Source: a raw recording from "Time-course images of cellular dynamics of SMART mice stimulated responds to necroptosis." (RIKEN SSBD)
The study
Cells from transgenic mice expressing SMART, an ECFP/Ypet FRET sensor built on a fragment of MLKL, are imaged live in culture. Peritoneal macrophages and embryonic fibroblasts are left untreated or given cell-death stimuli, some with a RIPK3 inhibitor or on Ripk3 or Mlkl knockout backgrounds, to examine what the sensor reports.

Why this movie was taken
It is the Ripk3 knockout member of a set comparing genotypes and treatments. Primary mouse peritoneal macrophages lacking Ripk3 are given 1 µM BV6 (IAP inhibitor) and 20 µM zVAD (caspase inhibitor); when these were added relative to the clip is unknown. Left, grey: summed CFP + FRET fluorescence. Right: same cells, hue is FRET/CFP ratio relative to the first two frames (blue 0.8 or less, cyan 0.95, green 1.1, yellow 1.25, red 1.4 or more). The ratio is designed to rise with RIPK3-MLKL activation. Hue is unreliable in dim areas and at moving edges; bleaching is not corrected. Widefield, 60x oil, 37 °C; 30 frames, 5 min apart, 0 to 145 min of a longer recording. Small crop, 0.107 µm per pixel, each panel about 43 µm wide.

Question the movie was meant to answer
How do the FRET/CFP ratio and the shape of macrophages lacking Ripk3 behave over time with BV6 + zVAD?

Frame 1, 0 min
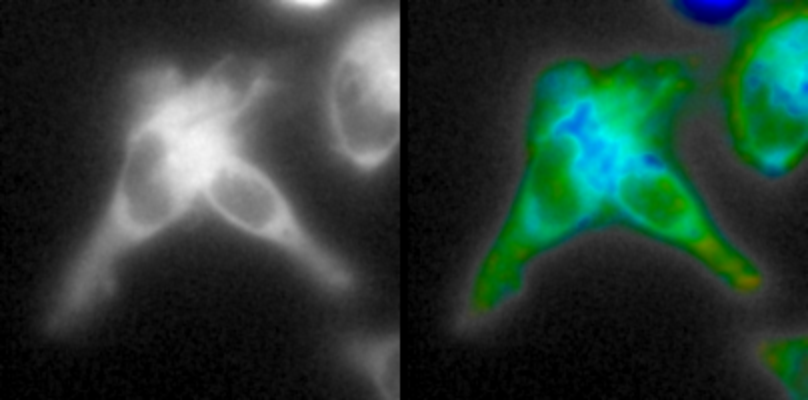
These peritoneal macrophages carry SMART, a FRET sensor built on a fragment of MLKL, the executioner of necroptosis. BV6 removes the IAPs, which favours assembly of death complexes containing RIPK1, and zVAD blocks caspase-8, which would otherwise restrain necroptosis or drive apoptosis. In wild-type cells, RIPK1 can then engage RIPK3, which phosphorylates MLKL so that it oligomerises and permeabilises the plasma membrane. These cells lack RIPK3, so that route should be cut, and the movie tests whether the sensor stays quiet and the cells stay intact.

At this point the central macrophages look alive and attached. They keep two long tapering processes and a ruffled, probably lamellar margin at the opposite end. SMART fills the cytoplasm and is much weaker over two smooth oval nuclei, so the sensor is largely cytoplasmic and has not leaked out. The nuclei belong either to two closely apposed cells or to one binucleate cell; no clear boundary settles it.

The FRET/CFP ratio sits near baseline, lower in the thick perinuclear cytoplasm and higher in the thin processes. That gradient probably reflects cell thickness and background rather than local activation. A very bright neighbour, only partly in view, has a distinctly low ratio; its state is unclear.

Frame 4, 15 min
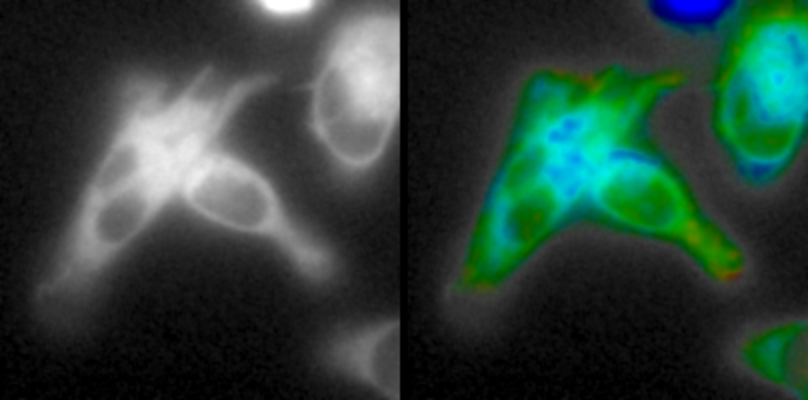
The macrophages are remodelling actively rather than dying. The margin opposite the long processes reshapes from frame to frame and by 15 min has drawn out into slender projections, probably actin-driven. SMART stays in the cytoplasm with no swelling, blebbing or abrupt dimming, so the plasma membranes look intact.

The left nuclear region changes most: a single long oval at 0 and 5 min is pinched at 10 min, and by 15 min a band of sensor-bearing cytoplasm separates two sensor-poor ovals. Mitosis is unlikely, because the cell never rounds up and SMART stays largely excluded. A nucleus bending or lobing as the cell moves, or two overlapping nuclei sliding apart, fits better; widefield imaging cannot tell whether the ovals remain joined.

The FRET/CFP ratio stays near baseline in the cell bodies. In the central pair, higher values are confined to thin tips and edges, where hue is unreliable. A round neighbour, partly in view, shows a brief rise in its dim nuclear region and along one side: that rim climbs from about 1.05 to 1.16 at 10 min and is back near 1.08 by 15 min. Its thick cytoplasm barely changes and the lower rim does not rise, so cell movement between the two exposures explains this better than activation. There is no sign of sustained sensor activation, as expected without RIPK3. The very bright neighbour remains low.

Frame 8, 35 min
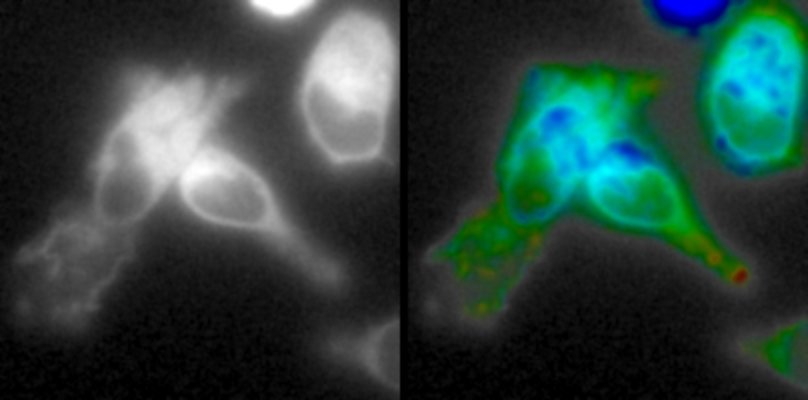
The left macrophage abruptly spreads its long process into a broad, thin lamella between 30 and 35 min. Curved folds cross this sheet, which fits actin-driven ruffling rather than the smooth swelling typical of necroptotic ballooning. Its dimness probably reflects thinness, since the cell body still holds SMART. The opposite margin extends and withdraws repeatedly, so protrusion is being redistributed in a living, motile cell.

The left nuclear region stays two-lobed throughout. A clear band separates the lobes at 20 min, a notch and a fainter band remain at 25 and 30 min, and by 35 min the smaller lobe opens almost continuously into the larger oval through a narrow neck. This near-rejoining favours a flexible, lobed nucleus, although overlapping nuclei remain possible. The right nucleus now sits in a sharply bounded, bright cytoplasmic rim, making two closely apposed cells more likely than one binucleate cell.

The FRET/CFP ratio in the bodies holds or drifts slightly down, possibly through bleaching. High values stay in the thin right process and lamella, where they are unreliable, so there is still no convincing sensor activation without RIPK3.

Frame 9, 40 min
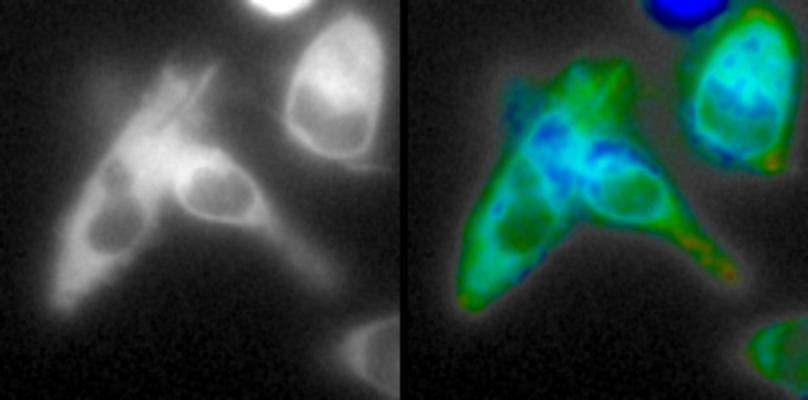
The left macrophage gathers its ruffled lamella back into a compact, tapering process within five minutes, and cytoplasm carrying SMART now fills it to the tip. This rapid reversal, with no loss of sensor, supports the earlier reading of a thin, motile sheet rather than a leaking or ballooning membrane. The opposite margin narrows at the same time and shows straight ridges, probably membrane folds or actin bundles under tension, so the cell seems to be shifting its mass toward the refilled process.

Its nuclear region keeps two unequal lobes, and the neck between them has tightened into a waist, which fits a flexible nucleus squeezed as the cell elongates; overlapping nuclei are still possible.

The FRET/CFP ratio falls toward baseline where the lamella has thickened, from about 1.11 to 1.02, which strengthens the case that its higher values came from thin, dim cytoplasm. The perinuclear cytoplasm stays low, so these RIPK3-deficient cells still show no sustained sensor activation.

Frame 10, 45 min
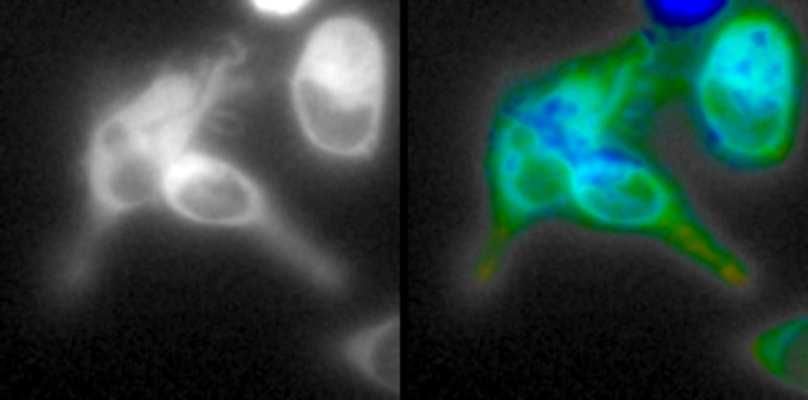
The left macrophage reverses direction: it draws its cytoplasm out of the process that had just filled and packs it around the nucleus and into the opposite side. The process is left as a faint, thin tail, while the opposite margin spreads a dim sheet toward the neighbouring cells. Curved and ring-like folds in this sheet suggest actin-driven ruffles, perhaps macropinocytic cups. The mass shift toward the process proposed at 40 min was therefore short-lived, and contraction at the rear with protrusion at the front probably drives this reversal.

The two sensor-poor ovals are separated by cytoplasm again, the smaller one now round and well apart. A lobed nucleus joined out of focus still fits, but the smaller oval could instead be a vacuole.

The FRET/CFP ratio rises in the tail as it empties and stays low in the bodies, again tracking thickness. SMART is retained without ballooning, so these RIPK3-deficient cells still show no necroptotic response.

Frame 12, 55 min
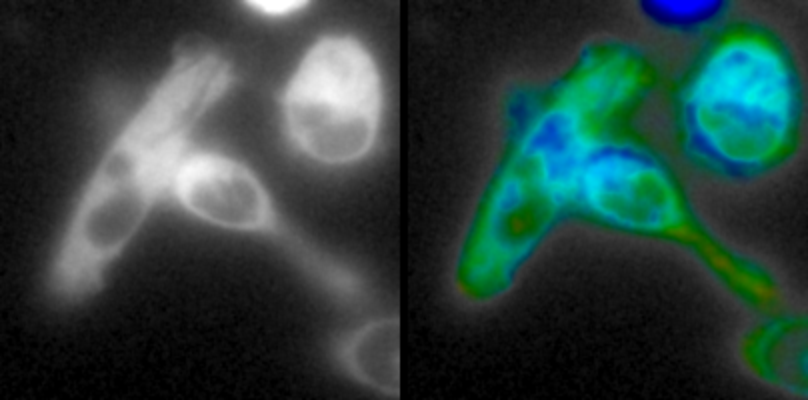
The left macrophage swings its cytoplasm back into the long process it emptied at 45 min, and repeats the earlier order of events: a thin, folded sheet spreads there by 50 min, then cytoplasm fills it into a blunt, thick arm by 55 min. Actin-driven protrusion followed by flow from the contracting body would explain this. The large nucleus shifts into the arm, while the opposite sheet gathers into a straight, ridged column, so the cell is now stretched between two competing ends. The 45 min retraction was therefore one swing of an oscillation, not a lasting change of direction.

The small oval stays separate as the large nucleus moves, which still fits either a nuclear lobe or a vacuole.

The FRET/CFP ratio falls in the arm as it fills but remains higher in the right cell's thinning process, again following thickness. The cell bodies stay low and retain SMART, so there is still no sign of necroptosis in these RIPK3-deficient cells.

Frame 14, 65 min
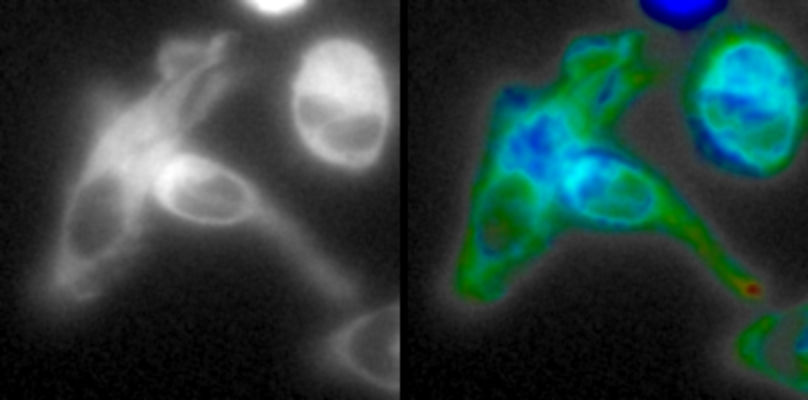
The left macrophage now pulls cytoplasm out of both ends towards its middle, instead of swinging it from one end to the other. By 60 min the filled arm frays into a thin ruffled edge, and the opposite column briefly sends a faint sheet towards the round neighbour. By 65 min that sheet has withdrawn and the column has opened into separate ridges with a rounded flap at its tip, while the sensor signal over the middle of the pair has risen by about 15%. Central contraction with continued actin-driven ruffling probably explains this; the flap is folded and confined to the tip, unlike necroptotic ballooning.

The small oval is gone by 60 min, and the large nucleus is longer by 65 min. This favours a nuclear lobe drawn back in, although a vacuole could have collapsed or left focus. The round neighbour's sensor-poor region, already stepped into two parts, is crossed by a clear sensor-bearing band by 65 min, either a fold or a boundary between two compartments.

The FRET/CFP ratio stays low in the bodies. Its only strong rise is at the right cell's dim process tip, where it is unreliable, so these RIPK3-deficient cells still show neither convincing activation nor lysis.

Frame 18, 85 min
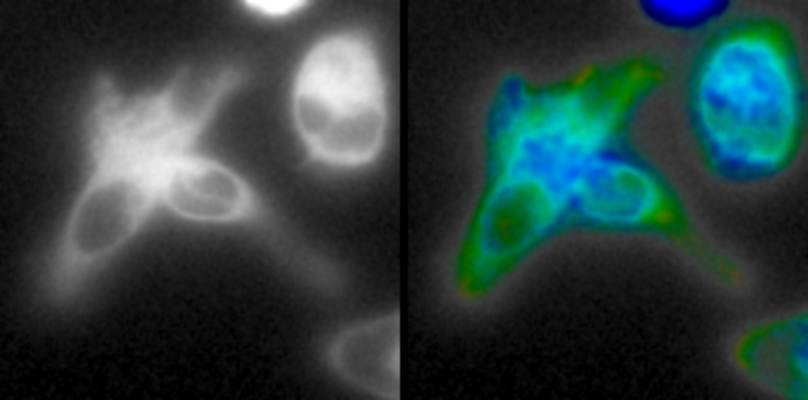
The left macrophage keeps redistributing its cytoplasm without leaving its position. The rounded flap is lost by 70 min and the column thins into a faint sheet by 75 min. By 85 min a second short projection splits that margin into two horns, with bright cytoplasm gathered between them and the nucleus, probably through renewed actin protrusion and central contraction. Its nucleus is rounder at 70 and 80 min, when the long process is short or emptied, and longer at 75 and 85 min, when it refills. Such reversible deformation fits a flexible nucleus, and the small oval does not reappear.

The right cell gradually empties its long process. A curved band crosses its nuclear region, probably a nuclear fold or overlying cytoplasm. The round neighbour elongates with small pointed projections, then rounds again, still sensor-filled.

The ratio rise at the right process tip fades without reaching the body. Cell bodies stay near or below baseline and retain SMART, so these RIPK3-deficient cells still show no sustained activation or lysis.

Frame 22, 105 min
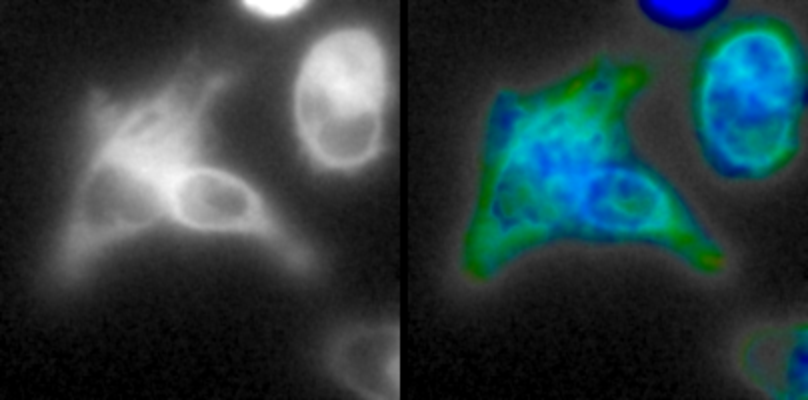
The right macrophage reverses the emptying seen up to 85 min: cytoplasm carrying SMART refills its process to a blunt tip by 90 min, and the process then shortens and thickens. The left macrophage extends its own process at the same time but draws it back by 95 min, and its nucleus moves with it toward the cell body. Centripetal contraction probably pulls both arms in, while the horned margin opposite keeps ruffling in place.

The left nucleus goes from a long oval at 90 min to rounder at 95 min, then becomes angular and finally broad, with a faint internal division, as expected of a soft nucleus under changing tension. The sharp band across the right nuclear region gives way to a hazy veil over its inner half, leaving only the end nearest the process dark. Overlying cytoplasm fits this, but a tilted nuclear fold is not excluded. The round neighbour keeps one larger and one smaller sensor-poor area, and keeps its sensor.

The FRET/CFP ratio is briefly raised along the thin right process at 90 min, then falls as it thickens, while the bodies drift slightly lower, possibly through bleaching. These RIPK3-deficient cells still show no activation, ballooning or lysis.

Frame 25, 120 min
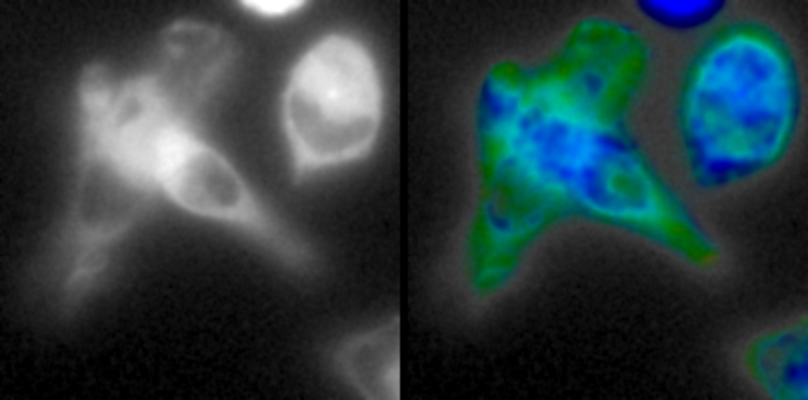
The left macrophage throws a large new lamella toward the very bright neighbour, from the margin that had been held in two horns. Only a faint spike is left there at 110 min. A broad, thin sheet fills in by 115 min and becomes a rounded lobe with a brighter, folded rim by 120 min. The rim suggests an actin-driven ruffle curling back. A blister is the alternative, but the cell body stays bright with SMART. A small knob at the other horn broadens into the margin, and a sensor-poor oval opens behind it, perhaps a macropinosome or a gap between folds. The long process thins and folds as cytoplasm concentrates centrally, blurring the nuclear outline.

The round neighbour pushes out a pointed foot, and its two sensor-poor areas now read as one crescent, which favours an intervening fold over two compartments. A compact bright spot of SMART, about 1 µm wide, stands out beside its nuclear region at 115 and 120 min. Its ratio is no higher than the cytoplasm around it, so it is probably a local sensor concentration or thicker cytoplasm, not a focus of activation.

The FRET/CFP ratio is higher in the thin lamella and processes but still low in the bodies, so these RIPK3-deficient cells remain motile and intact, without convincing activation.

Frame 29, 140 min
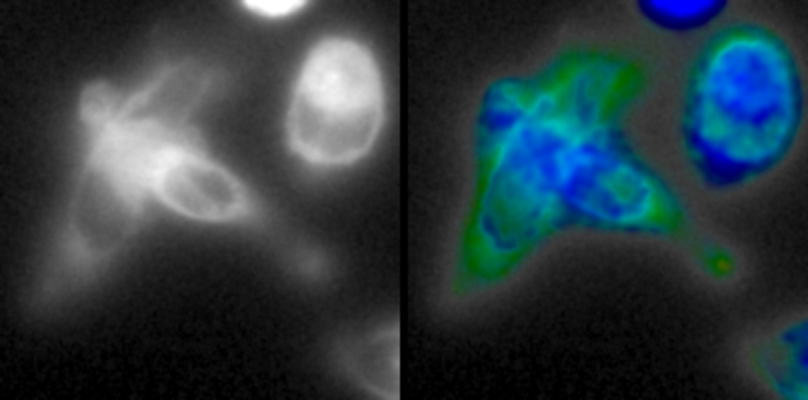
The left macrophage collapses the rounded lobe it had just thrown out. By 125 min a pointed sheet with straight ridges has replaced it. The sheet folds into a blunt tip at 135 min and is ridged and thin again at 140 min. Such rapid remodelling favours an actin-driven ruffle over a blister. The knob on the other horn persists as a small rounded lobe, and the sensor-poor oval behind it narrows to a slit, as a gap closing between folds would. At the opposite end the long process spreads into a broad, dim sheet at 130 min, withdraws by 135 min and extends again at 140 min. The nucleus is blurred under the sheet, and is a clear oval at 135 min and longer at 140 min.

The right macrophage swings its cytoplasm too: its process fills to a blunt tip at 130 min, drains to a faint strand at 135 min and holds a small terminal bulb at 140 min. A band again divides its nuclear region by 135 min, so a nuclear groove is possible after all. The round neighbour withdraws its foot, its sensor-poor crescent splits and rejoins, and its bright SMART spot persists.

The FRET/CFP ratio is raised only in thin or dim parts, including the bulb at about 1.14. The knob reads low, near 0.87 at 140 min, as do the bodies, which retain SMART. Neither sensor activation nor lysis is evident without RIPK3.

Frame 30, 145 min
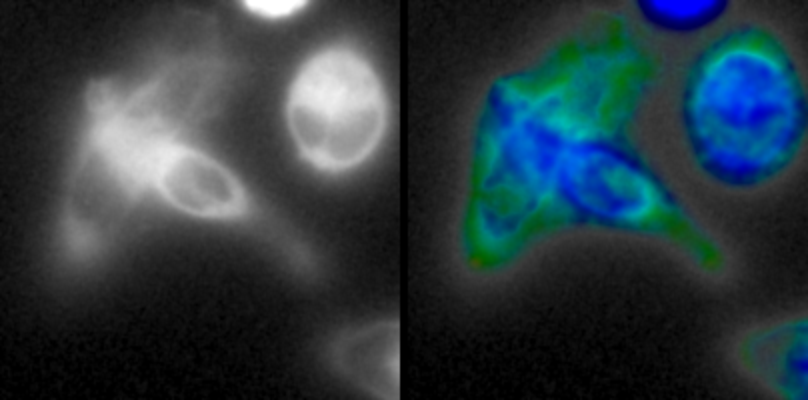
The left macrophage is still protruding at one margin while it retracts at another. The ridged sheet toward the very bright neighbour spreads again into a broad, faint, folded lamella. The knob on the other horn shrinks to a small angular projection, so it was probably a ruffle or transient lobe rather than a growing blister. The long process shortens and SMART-bearing cytoplasm gathers at its blunt tip, probably by contraction from the far end.

The right macrophage's process becomes a continuous taper again, and its terminal bulb disappears. The raised tip ratio eases with it, from about 1.14 to 1.09, so the bulb was a passing unevenness in a thin process rather than a lasting local activation. In the round neighbour, a sensor-bearing band again splits the sensor-poor crescent, and the bright SMART spot is no longer distinct.

The cell bodies stay at low FRET/CFP, about 9% below their starting value, and keep their sensor to the end of the clip; the central pair's summed fluorescence stays within about 5% of its starting value throughout. Over these 145 min the RIPK3-deficient macrophages move and ruffle without sustained SMART activation or lysis. This is consistent with a need for RIPK3, though the clip lacks a wild-type comparison and the time since treatment is unknown.

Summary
SMART reports RIPK3-MLKL activation through a rising FRET/CFP ratio. BV6 with zVAD favours RIPK1-RIPK3 signalling in competent cells, but these macrophages lack RIPK3, so the path to MLKL should be cut. Throughout the clip they behave as living, motile cells. The left macrophage spreads its long process into a thin lamella by 35 min, fills it with cytoplasm at 40 min, empties it by 45 min and refills it by 55 min. It draws both ends inward by 65 min, then ruffles between two horns. A new lobe appears at 115 to 120 min, collapses by 125 min and is followed by another broad sheet at 145 min. The right macrophage alternately thins and refills its process. Actin-driven protrusion and actomyosin contraction probably power these changes. The left nucleus deforms reversibly. Cytoplasmic SMART is retained, with the central pair's summed fluorescence within about 5% of its starting value. The ratio in the cell bodies drifts down while higher values mostly follow thin regions.

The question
The cell bodies show no sustained FRET/CFP rise: they start slightly below baseline and fall steadily, from about 0.95 at 0 min to 0.90 at 105 min and 0.87 at 145 min. Higher values sit in thin processes and edges, as at the right tip at 65 min, and ease when cytoplasm refills them. The round neighbour's rim rises briefly at 10 min and recovers by 15 to 20 min, while its thick cytoplasm barely changes. Shape changes continually, but the cells neither balloon persistently nor lose their sensor; compare 0, 40, 105 and 145 min. The movie clearly describes these few cells over this window. It answers only partly whether RIPK3 is required, because it contains no wild-type comparison or proof that the drugs acted, treatment time is unknown, and activation could come later. The downward drift, whatever its cause, could also mask a small rise.

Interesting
First, the left macrophage shuttles cytoplasm between opposing ends, especially from 35 to 65 min. Competing protrusive fronts coupled by contraction could explain this. The shuttling is clear, the mechanism a guess. LifeAct imaging with ROCK or Arp2/3 inhibitors, with and without BV6 + zVAD, would test both mechanism and drug dependence.

Second, the left nuclear region changes from one long oval at 0 min to two unequal lobes from 15 to 55 min, nearly rejoined at 35 min, and one oval again from 60 min. A soft nucleus squeezed by contraction fits with moderate confidence; vacuoles or overlapping nuclei remain possible. Confocal stacks with a DNA dye and lamin marker would decide.

Third, the ratio falls by about 9% in the central cells and 11% in the round neighbour. I am confident of the fall, not its cause. Faster Ypet than ECFP bleaching is possible, but two companion clips of untreated wild-type cells fall only about 6% over the same span, much of it early, so uniform bleaching may not be the whole story; exposure could differ between recordings. A shared physiological change, such as cytosolic pH or energy state, is an alternative: in L929 cells the uncoupler CCCP lowers the SMART ratio even before the membrane becomes permeable (PMC6203740). Varying the exposure interval, untreated Ripk3-knockout controls and a phosphorylation-dead or otherwise non-responsive SMART would separate these.

